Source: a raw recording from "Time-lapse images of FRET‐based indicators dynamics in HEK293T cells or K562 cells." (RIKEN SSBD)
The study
Clustered protocadherins are cell-surface adhesion proteins involved in neuronal self-recognition. Two separately transfected populations of live human HEK293T cells, one carrying a FRET donor and the other an acceptor on mouse protocadherin ectodomains, were mixed and imaged 24 h later on an Olympus FV1000 confocal.

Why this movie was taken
It is one of many acceptor-photobleaching recordings comparing original with optimized linkers and matched with mismatched protocadherin pairs. This is a mismatched pair with optimized linkers: γB2 with mTurquoise2 in EC1, and γB2γA3 chimera (γB2 with EC2-EC3 from γA3) with Venus in EC5, both without the intracellular domain. Both panels show the same 27.6 x 7.2 µm field at one cell-cell contact: top, cyan, donor (405 nm excitation); bottom, yellow, directly excited acceptor (515 nm), not a FRET channel. One plane, 60x, 60 frames about 1.04 s apart, 0 to 61.2 s. Between frames 10 (9.3 s) and 11 (10.5 s), a full-power 515 nm pulse was aimed at an undrawn 2.8 µm circle centred 14% from the left and 38% from the top of each panel. In this assay, donor brightening there would indicate FRET. Lightly smoothed, enlarged 3x (0.046 µm per pixel), fixed contrast per channel, no drift or fading correction.

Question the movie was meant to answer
Does donor signal in the targeted spot change after the bleaching pulse, and how do both channels behave there and elsewhere over the minute?

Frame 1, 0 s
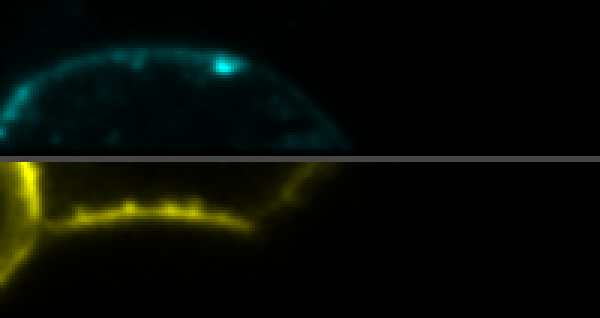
Clustered protocadherins normally recognise identical partners across a cell contact: in structural studies, EC1–EC4 of opposing molecules pair antiparallel, EC1 against EC4 and EC2 against EC3. This brings a fluorophore in one molecule's EC1 close to one in its partner's EC5. Here the γA3 EC2–EC3 in the chimera should disrupt that match, so little trans pairing is expected. Bleaching Venus tests this: any donor that had been losing energy to nearby Venus should brighten.

Before the pulse, a donor cell bulges against at least one Venus-expressing neighbour. Its domed mTurquoise2-labelled membrane follows the same curve as the neighbour's Venus-labelled edge, and the target straddles this shared contact. A second Venus cell probably adjoins at the left, where the strongest Venus band looks like a boundary between two acceptor cells, with two membranes contributing and possibly self-matched chimera pairing.

Both proteins reach the surface but are uneven: donor concentrates in one membrane-associated spot outside the target and toward the left contact, while Venus forms small clusters along the interface. Faint donor puncta inside the cell are probably trafficking vesicles. Overlap shows only that the membranes are apposed within optical resolution; endogenous adhesion molecules could hold them together without protocadherin binding.

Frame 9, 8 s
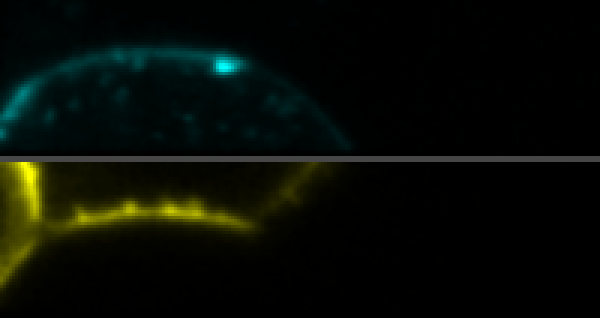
The contact is stable before the pulse, while donor protein keeps moving inside its cell. mTurquoise2-labelled puncta appear in new places almost every second, too quickly to follow individually. This fits motor-driven vesicles crossing the optical plane, which in other cells can move about a micrometre per second; whether they are heading to or from the surface is unknown.

By contrast, the bright donor accumulation at the membrane and the Venus clusters barely move. The Venus clusters bulge into the acceptor cell, so they may be small membrane folds or vesicles held just beneath the contact rather than flat adhesive patches.

At the right end of the arc the two membranes part, and both proteins drop to about a third of their contact brightness on the free edges. Retention of each protein in the contact could cause this, but so could free membranes that tilt more through the optical section. Neither membrane shows a sustained brightness change near the target, giving a steady baseline against which to judge donor recovery.

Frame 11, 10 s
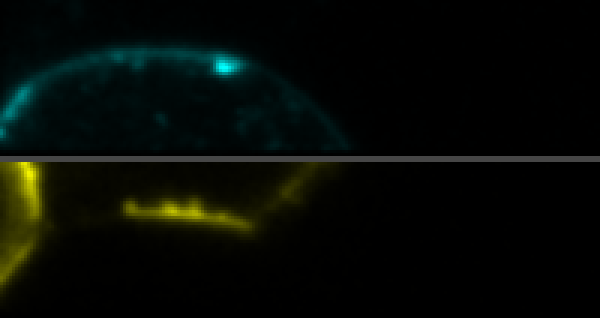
The pulse has destroyed Venus fluorescence along the targeted stretch of contact, but the donor there does not brighten. Between 9 and 10 s about nine-tenths of the chimera signal, including one cluster, vanishes. The protein itself presumably remains, with its fluorophore bleached. The loss tapers off outside the 2.8 µm target: the Venus cluster just beyond it loses about two-fifths of its signal yet remains clearly visible, and the neighbouring acceptor boundary dims by about a sixth, more at its nearest part. That gradient fits spilled light, with some diffusion during the pulse possible.

mTurquoise2 on the matching donor membrane stays within about 1–2% of its earlier brightness. With most nearby acceptor gone, substantial energy transfer should have appeared as a step up; in matched recordings from the same set, this pulse raises donor signal by about 30–55%. Its absence fits the expected failure of γB2 to pair with the γA3-bearing chimera, leaving room only for a change of a few percent. Fewer donor puncta are visible nearby, but they were already changing from frame to frame, so this is not evidence of a pulse effect.

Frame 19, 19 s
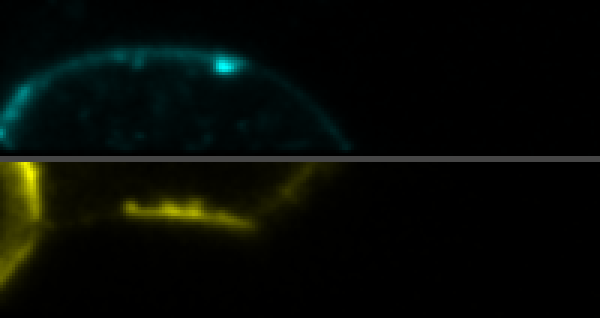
Unbleached chimera is barely refilling the targeted membrane. Venus there climbs from about 9% to 13% of its earlier level within roughly four seconds of the pulse, then levels off. Venus signal in the adjoining acceptor interior also rises, so part of the gain may come from there. A small mobile fraction could explain the rest, or a little Venus returning from a reversible dark state, as is known for fluorescent proteins (PMC4169462). The border with the cluster beside the target is no wider than just after the pulse. A protein diffusing freely at 0.1 µm²/s, plausible for a membrane protein, would spread about a micrometre in this time and blur that edge, so most chimera at the border must be much less mobile. The construct lacks its intracellular domain, so direct anchoring through that tail cannot explain this. Cis association between ectodomains, crowding in the contact or trapping in membrane folds are possible causes.

This slow return keeps the FRET test valid: mTurquoise2 in the target has had few fresh acceptors, yet shows no delayed brightening. That still fits little or no trans pairing.

Donor puncta keep appearing and vanishing throughout the cell, so the pulse did not visibly stop trafficking, and their apparent scarcity just after it was ordinary fluctuation.

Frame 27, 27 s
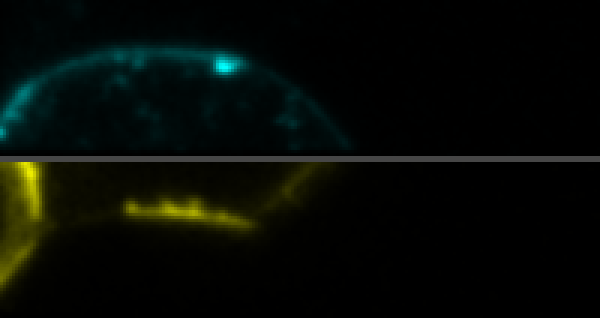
The two proteins share the contact zone but not a fine pattern within it. Both are about three times brighter along the contact than on the free edges, whereas the brightest mTurquoise2 spot has no Venus peak opposite it, and the Venus clusters have no donor clusters of matching shape and brightness. This mismatch does not by itself argue against trans pairing: in matched recordings from the same set, where bleaching Venus does brighten the donor, the two patterns along the contact are just as unrelated. The accumulations are probably made within each cell, by membrane folding, trapped vesicles or association between neighbours on the same membrane.

Seventeen seconds after the pulse, the targeted membrane carries only a faint Venus line, no brighter than at 19 s. At most a small mobile fraction of chimera has returned, because the adjoining cluster keeps its place and sharp border. Donor in the target remains steady.

Inside the donor cell, puncta and short streaks still come and go. One streak reaches about a micrometre inward from a stable membrane spot at 26 s and is gone a second later, so it may be a tubular carrier or a passing vesicle; delivery or uptake cannot be distinguished.

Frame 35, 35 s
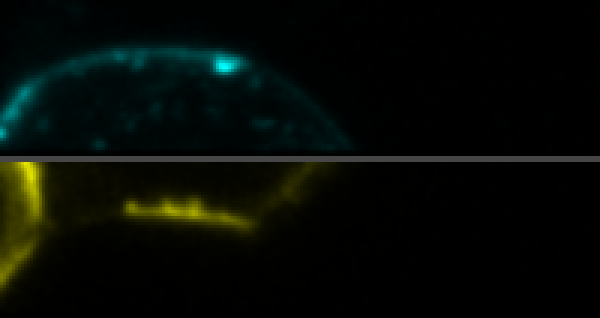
The chimera along the contact stays almost immobile, and the donor still shows no sign of release from energy transfer. By 25 s after the pulse, a protein diffusing at only 0.01 µm²/s would have spread about 0.7 µm, yet the Venus cluster beside the bleached stretch keeps its sharp edge. Venus in the target has stayed level, at about an eighth of its original brightness, since a few seconds after the pulse, so whatever small fraction could return has already done so. mTurquoise2 in the target remains a steady, dim line.

Donor carriers differ in their behaviour. One punctum near the left contact lies within a few tenths of a micrometre of the same place at 28 s and from 30 to 32 s; at 29 s it cannot be told apart from signal against the contact. By 33 s it has gone, and a similar punctum sits just over a micrometre away, where it remains at 34 s. This could be a tethered vesicle that resumed motor-driven transport, or simply a different vesicle. A streak also extends inward from a membrane spot just beyond the target at 28 s and is gone by 30 s, while the spot remains. That spot may be where carriers dock or form, but a chance passage cannot be excluded.

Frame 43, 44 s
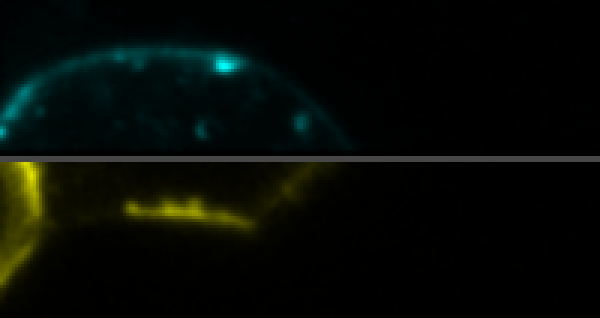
The donor cell keeps moving cargo beneath a contact whose surface proteins barely rearrange. At the left contact an mTurquoise2-labelled punctum lies against the membrane at 37 s, and at 38 and 39 s a wedge of signal juts inward there, reaching roughly a micrometre by 39 s. By 40 s only a punctum remains beside the membrane, and it lingers for several seconds. A carrier may have docked, fused or budded there, but overlap in this single plane cannot tell these apart. Also at 39 s, a streak just over a micrometre long runs inward beside the bright membrane accumulation. By 40 s it is gone, leaving only a punctum near its inner end. It may be a tubular carrier that rounded up or a vesicle blurred by fast movement. The accumulation keeps its place and its signal stays constant within a few percent, so passing carriers are not measurably depleting it.

Venus also forms a weak, stationary spot on the acceptor edge that has peeled away from this donor cell. Contact with the donor membrane is therefore not needed to hold such a spot, which supports folding, trapped vesicles or association within the acceptor cell.

Thirty-four seconds after the pulse, the targeted membrane has regained little Venus, and its donor still shows no brightening. The unbleached Venus along the contact has dimmed by about a tenth since the pulse, most simply through slow bleaching during imaging.

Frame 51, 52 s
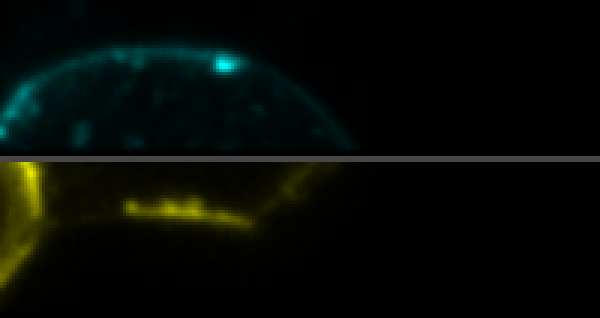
The donor cell's trafficking is clearer in this interval, because a few carriers last long enough to suggest paths. Between 48 and 49 s, two mTurquoise2-labelled puncta each appear to shift a little over a micrometre deeper into the cell, in roughly the same direction. If each is the same vesicle, that speed suits motor-driven transport, and nearly parallel paths could mean similarly oriented microtubules; at this sampling, different vesicles could give the same impression. One keeps a plausible path until 52 s, but the other becomes ambiguous. At 51 s a streak reaches inward from the left contact and is gone at 52 s, so transient elongated carriers occur there too.

Two small donor spots on the membrane near the target hold their positions throughout, unlike these carriers, suggesting tethered or folded membrane.

Forty-two seconds after the pulse, targeted Venus is still only a faint trace and the donor there has not clearly brightened, so neither slow chimera exchange nor absence of detectable FRET needs revising.

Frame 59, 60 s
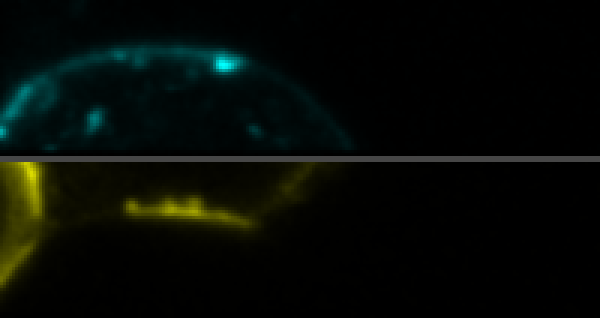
The donor cell keeps shuttling cargo while the contact beside it stays fixed. Several mTurquoise2-labelled puncta lie beneath the left contact at 57 s, but by 59 s their arrangement has changed. At 60 s a much brighter, elongated body about a micrometre long appears there. That is too sudden for new synthesis, so it is probably a larger endosome or vesicle cluster entering the focal plane. A loop-like patch just under the left contact at 60 s could be another such compartment or folded membrane, but one frame cannot settle this.

Fifty seconds after the pulse, Venus in the target is still a faint trace and the neighbouring cluster keeps its sharp edge. Even diffusion at 0.01 µm²/s would have blurred it by about a micrometre, so most chimera there is nearly immobile. Recovery is just as small in matched recordings from the same set, so failure to pair across the contact has not made the chimera noticeably more mobile. Donor in the target stays within about 1–2% of its starting level, so this contact shows no detectable FRET, as expected for a mismatched pair and unlike those matched contacts, where the donor brightens by about 30–55%. Weak binding, or pairing that holds the fluorophores too far apart, remains possible.

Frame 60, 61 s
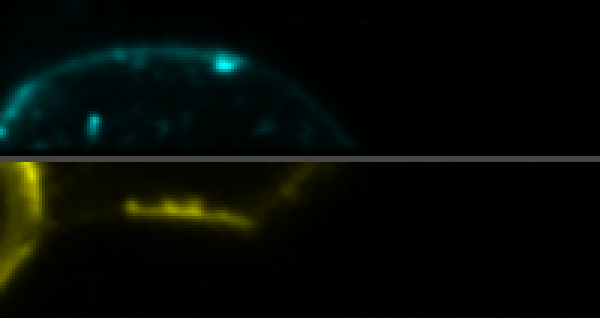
The large donor compartment that appeared at 60 s remains in the next frame, so it is a real body that lingers rather than a carrier caught in passing. It stays within a few tenths of a micrometre of its earlier position, but turns more upright, narrows and brightens toward the end nearer the contact. A tethered endosome or vesicle cluster tilting in the focal plane would do this. The loop-like patch under the left contact has faded, which makes a stable membrane fold less likely and favours a mobile compartment that left the plane or changed shape. Other faint mTurquoise2 puncta have again rearranged within a second.

The two donor spots on the membrane near the target hold their places. Targeted Venus remains a faint trace beside a sharp-edged cluster, and the donor there has not brightened measurably. The recording therefore ends with no detectable FRET and chimera that is mostly immobile over about 50 s.

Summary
Clustered protocadherins recognise matching partners across a contact through antiparallel EC1–EC4 pairing, which brings EC1 and EC5 tags close together. EC2–EC3 largely set the specificity (PMC5001838), so the γA3 EC2–EC3 in the chimera should prevent pairing here. From 0 to 9 s, the mTurquoise2-labelled donor membrane and a neighbour's Venus-labelled membrane follow the same arc. Both are about three times brighter there than on their free edges, and each is uneven. By 10 s the pulse has destroyed about nine-tenths of the Venus fluorescence along the target and part of it just beyond, while the donor membrane opposite does not change.

Venus in the target regains only about 4% of its original level within roughly four seconds, then stays flat to 61 s. The cluster beside it keeps a sharp edge, so most chimera there is nearly immobile. The donor's bright membrane accumulation also holds its place. Inside the donor cell, mTurquoise2-labelled puncta and streaks rearrange almost every second, probably as vesicle traffic. At 38–39 s a wedge of signal juts from the left contact and leaves a punctum behind; a larger compartment appears at 60 s and persists at 61 s. The contact therefore stays fixed beside active trafficking.

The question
Donor signal in the target does not change: its mean stays within about 1–2% of the level before the pulse, both just afterwards and over the last 20 s. Venus there falls to about 9% and levels off near 13%. Elsewhere, the Venus cluster just outside the target loses about two-fifths at the pulse and the neighbouring acceptor boundary about a sixth, tapering with distance as spilled light would. Unbleached Venus along the contact then fades by a further 15% or so, most simply through imaging. Donor membrane keeps its brightness; one small donor spot at the target's rim brightens by about 5%, but gradually rather than in a step at the pulse. Only donor puncta vary strongly.

The movie answers clearly for this contact: no detectable FRET. The test can detect it, because three matched recordings from the same set (two γB2 pairs and one chimera self-pair) brighten by about 30–55% at the pulse, whereas a second mismatched recording changes by only about 3%. This fits a mismatched pair, but does not exclude weak or differently oriented binding. Comparing linkers needs the original-linker recordings.

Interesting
1. Chimera is nearly immobile although it lacks its intracellular domain and shows no detectable trans FRET. Venus recovers just as little in the matched recordings, so trans pairing is probably not what holds it. Cis association, crowding or membrane folding could. I am confident about the slow exchange, but not its cause. Repeat the bleaching on free membrane and with cis-interface mutants, and use electron microscopy to look for folds.

2. The brightest donor spot has no matching Venus peak, and Venus clusters lack donor counterparts. The same mismatch occurs in matched pairs that do show FRET, so it says little about binding; each cell probably makes its own accumulations. Yet both proteins are brighter along the whole contact, even in this mismatched pair. Confidence is moderate, because only one plane was imaged. A membrane dye and three-dimensional imaging would separate tilt and folds from protein enrichment; cells without a labelled partner would test whether contact matters.

3. Moving puncta are obvious in the donor cell but not in the acceptor cell. The ectodomain tags would face the vesicle lumen, where acid quenches Venus far more than mTurquoise2, so acidic endosomes could be hidden in the acceptor cell. This is a guess; expression or trafficking may differ. Swap the fluorophores, or neutralise endosomes with bafilomycin, and add endosome markers.

